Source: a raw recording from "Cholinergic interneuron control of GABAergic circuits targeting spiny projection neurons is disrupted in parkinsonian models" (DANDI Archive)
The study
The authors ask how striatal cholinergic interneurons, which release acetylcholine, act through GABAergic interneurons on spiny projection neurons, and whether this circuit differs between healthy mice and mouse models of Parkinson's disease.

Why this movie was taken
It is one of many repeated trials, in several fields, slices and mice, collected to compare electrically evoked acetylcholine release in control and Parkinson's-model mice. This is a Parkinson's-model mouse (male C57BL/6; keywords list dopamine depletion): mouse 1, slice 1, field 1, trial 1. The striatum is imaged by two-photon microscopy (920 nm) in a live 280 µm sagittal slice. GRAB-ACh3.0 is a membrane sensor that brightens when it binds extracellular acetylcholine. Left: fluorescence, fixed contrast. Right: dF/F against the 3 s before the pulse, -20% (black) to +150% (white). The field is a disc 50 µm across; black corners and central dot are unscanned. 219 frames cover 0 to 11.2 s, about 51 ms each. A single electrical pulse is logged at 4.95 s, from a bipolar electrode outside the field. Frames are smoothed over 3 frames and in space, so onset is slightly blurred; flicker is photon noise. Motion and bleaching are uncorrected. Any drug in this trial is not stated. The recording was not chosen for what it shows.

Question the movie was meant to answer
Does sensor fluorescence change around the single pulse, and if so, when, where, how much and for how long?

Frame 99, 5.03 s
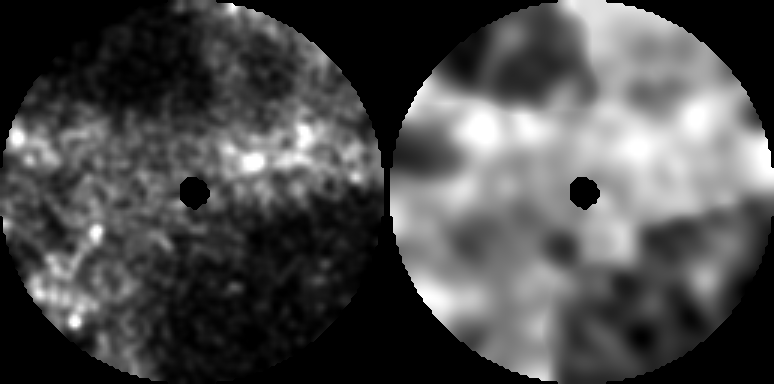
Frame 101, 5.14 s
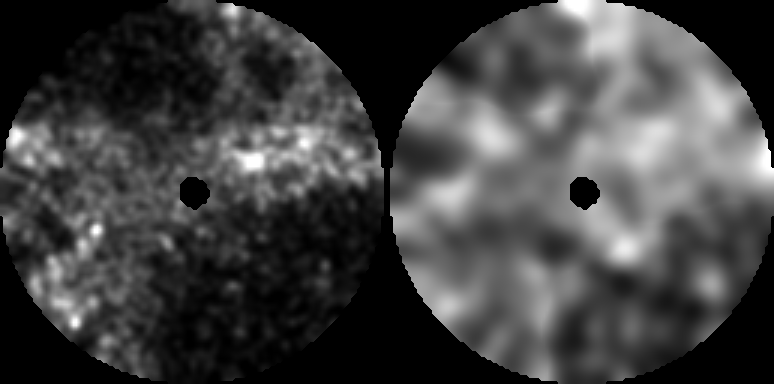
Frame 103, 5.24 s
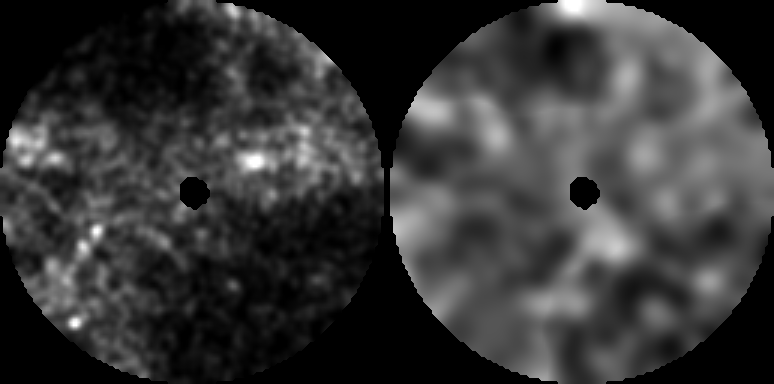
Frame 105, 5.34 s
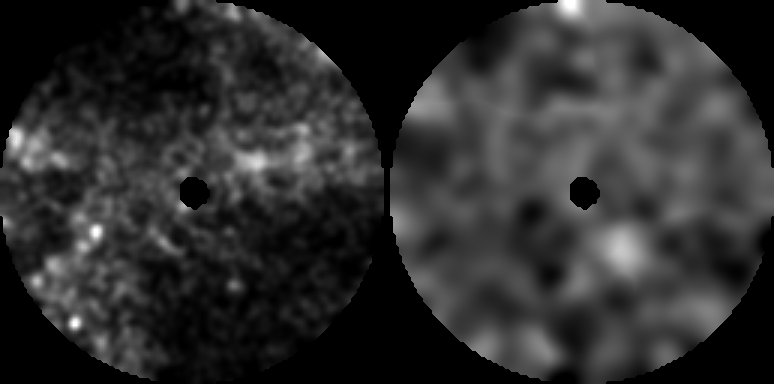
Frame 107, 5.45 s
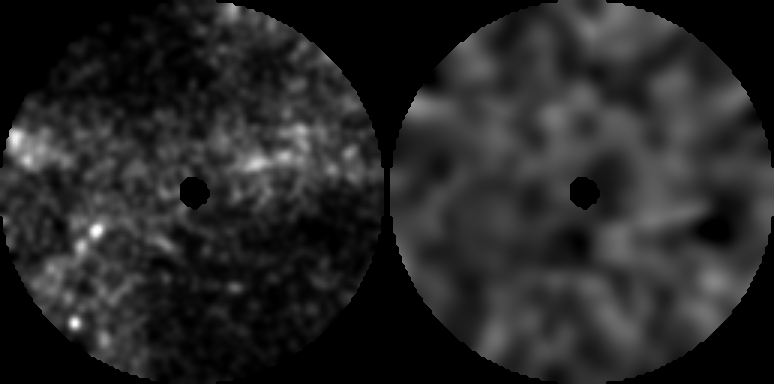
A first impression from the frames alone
Sensor-poor areas lose their acetylcholine signal about half as fast as the neuropil. From measurements in the earlier notes: relative to their own baseline, the dim areas rise 55-75% and are still about 45% up at 5.34 s and 35% up at 5.45 s, when brighter neuropil is at about 30% and 15-20%. They halve in about 0.4 s, against a little over 0.2 s. The lag is shared over hundreds of square micrometres and is gone by 6.01 s, so it is unlikely to be noise in one spot. Established knowledge: acetylcholinesterase and diffusion set clearance, with sensor unbinding as a limit. Inference: axon bundles or cell bodies may have less enzyme or hinder diffusion, so acetylcholine could linger there. Out-of-focus light should copy the neuropil's time course, so it explains the lag poorly.

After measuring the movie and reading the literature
Acetylcholine signal lingers in one dim patch
After one electrical pulse in a mouse brain slice, the acetylcholine signal in one large sensor-poor area, and less certainly in a second, was weaker and faded later than in nearby tissue, clearly in only one of six recordings and for a cause that was not tested.

The tests that would decide the cause could not be run: no other trial of this field is offered, and there is no bundle, soma or enzyme label and no cholinesterase inhibitor. What follows is one trial.

After the pulse the sensor brightened across the field. Neuropil peaked at about 85% and reached half of its early level 0.32 s after the pulse. The large dim area below the centre peaked at 62% and took 0.52 s; the dim area above peaked at 76% and took 0.51 s, but with an interval (0.26-0.59) that includes the neuropil value. The first reader's percentages are reproduced. So both dim areas look slower, and one of the two is secure: bottom z 4.6, top z 2.8, and only the bottom differs from a scaled copy of the neuropil trace beyond all 113 placebos. That placebo test is generous, since it also flags a control area whose decay is normal.

Could processing have made it? The 3-frame smoothing is the same everywhere, spatial blur pulls dim areas towards neuropil timing, a constant offset cannot change normalised decay, and simulated clipping hardly matters. No lateral shift is seen. Picking a single trial could matter, and small z motion is not excluded. Removing the rim and one slow spot reduces the lag from 0.10 to 0.04 s without abolishing it.

It is clear in 0 of 5 other movies. Ten dim areas there include none that is clearly slower; two at the edge of a field in the same slice lean that way, one elsewhere is reversed. Those areas are smaller or less dark, so this is weak evidence against generality. Nothing ties the effect to the Parkinson's model.

My preferred reading is diffusion: acetylcholine released outside enters the dim area late and leaves as neuropil clears. The late rise of the bottom area, and lag estimates increasing with depth, fit. Against it, late/early is flat with depth, the top area has no late rise, and a 145 um2 hole in the same slice shows almost no lag. Low cholinesterase or hindered diffusion, the first reader's idea, is equally untested, and noise remains a serious rival.

The source passages read compare kinetics between genotypes only. The nearest opened work is simulation showing slower glutamate-sensor signals away from release (PMC7255799); a striatal model names uneven cholinesterase as an omission. Eight searches found no measurement of this in striatum. What is left as new is one example.

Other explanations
- Single-trial, low-photon noise creating or enlarging the lag (about 25%). For: 0 of 5 clear repeats; top placebo 8/113; placebos overlap, and the same test gives 0/60 in a control area with no real decay difference (0.16 vs 0.15), so it is over-sensitive. Against: bottom z 4.6; persists without rim and slow spot.
- Less cholinesterase or hindered diffusion in dim tissue, the reader's idea (about 15%). For: predicts slow decay, and flat late/early with depth suits it. Against: does not need the late rise; 0 of 10 dim areas elsewhere are clearly slower. Not separable here.
- Optical or scanning effect (about 13%): signal from other depths, rim effect, or small z motion. For: rim dim areas look slower in three other movies; the main excess is largest near the rim. Against: survives at r<150 px and radius matching; no whole-pixel shift; bright landmarks return near baseline by frames 104-112 (dF/F 0.03-0.09; one faint streak stays at about -0.1, within noise). Z motion is not excluded. Scattered neuropil light would copy neuropil timing.
- Clipping, offset or display scaling: about 2%.
- Sensor buffering predicts slower decay where sensor is dense, the opposite.

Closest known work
Nearest: PMC7255799 (opened): glutamate-sensor simulations; signals are faster close to the release site, and more indicator slows decay. Same: slower away from release. Differs: glutamate, single synapse, simulated, no tissue compartments. Left as new: one measured example, in one trial, of a slower GRAB-ACh signal in a sensor-poor striatal area.
- PMC8878708 (opened): striatal acetylcholine reaction-diffusion model; notes homogeneous cholinesterase is assumed and may be wrong. No measurement.
- PMC13449880 (opened): striatal slice GRAB-ACh3.0; cholinesterase inhibition lengthens single-pulse half-life. Passages read have no within-field comparison.
- PMC13320840 (source, opened): kinetics compared between genotypes only, in passages read.
- PMC11616140, PMC13174615, PMC6152031: seen in searches, not opened.

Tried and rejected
- Strict deep ROIs: too noisy; bottom peaked at frame 104.
- Ranking pixels by baseline: lowest bin of rec_16208063 seemed slower (0.45 vs 0.34 s), but at r<150 px late/early is 0.33 vs 0.32.
- Slow spot near (232,245) as sole cause: without it the bottom area is 0.48 vs 0.21; without spot and rim 0.38 vs 0.20. An earlier interval for that subset reached down to 0.22.
- Pooled low-pass fit without radius matching: gave 0.07 s for both areas together and 0.10 s for a 49 um2 area in rec_16208063; replaced by a check, which shows the pooled lag came mostly from the bottom area.
- 'Top-right hole' ROI and r 178-190 rings: discarded, they may include unscanned pixels.
- Motion: a check failed, redone at whole-pixel precision.
- dF/F falling with depth (0.61, 0.44, 0.32) is not used as evidence for diffusion, since constant background would give it too.

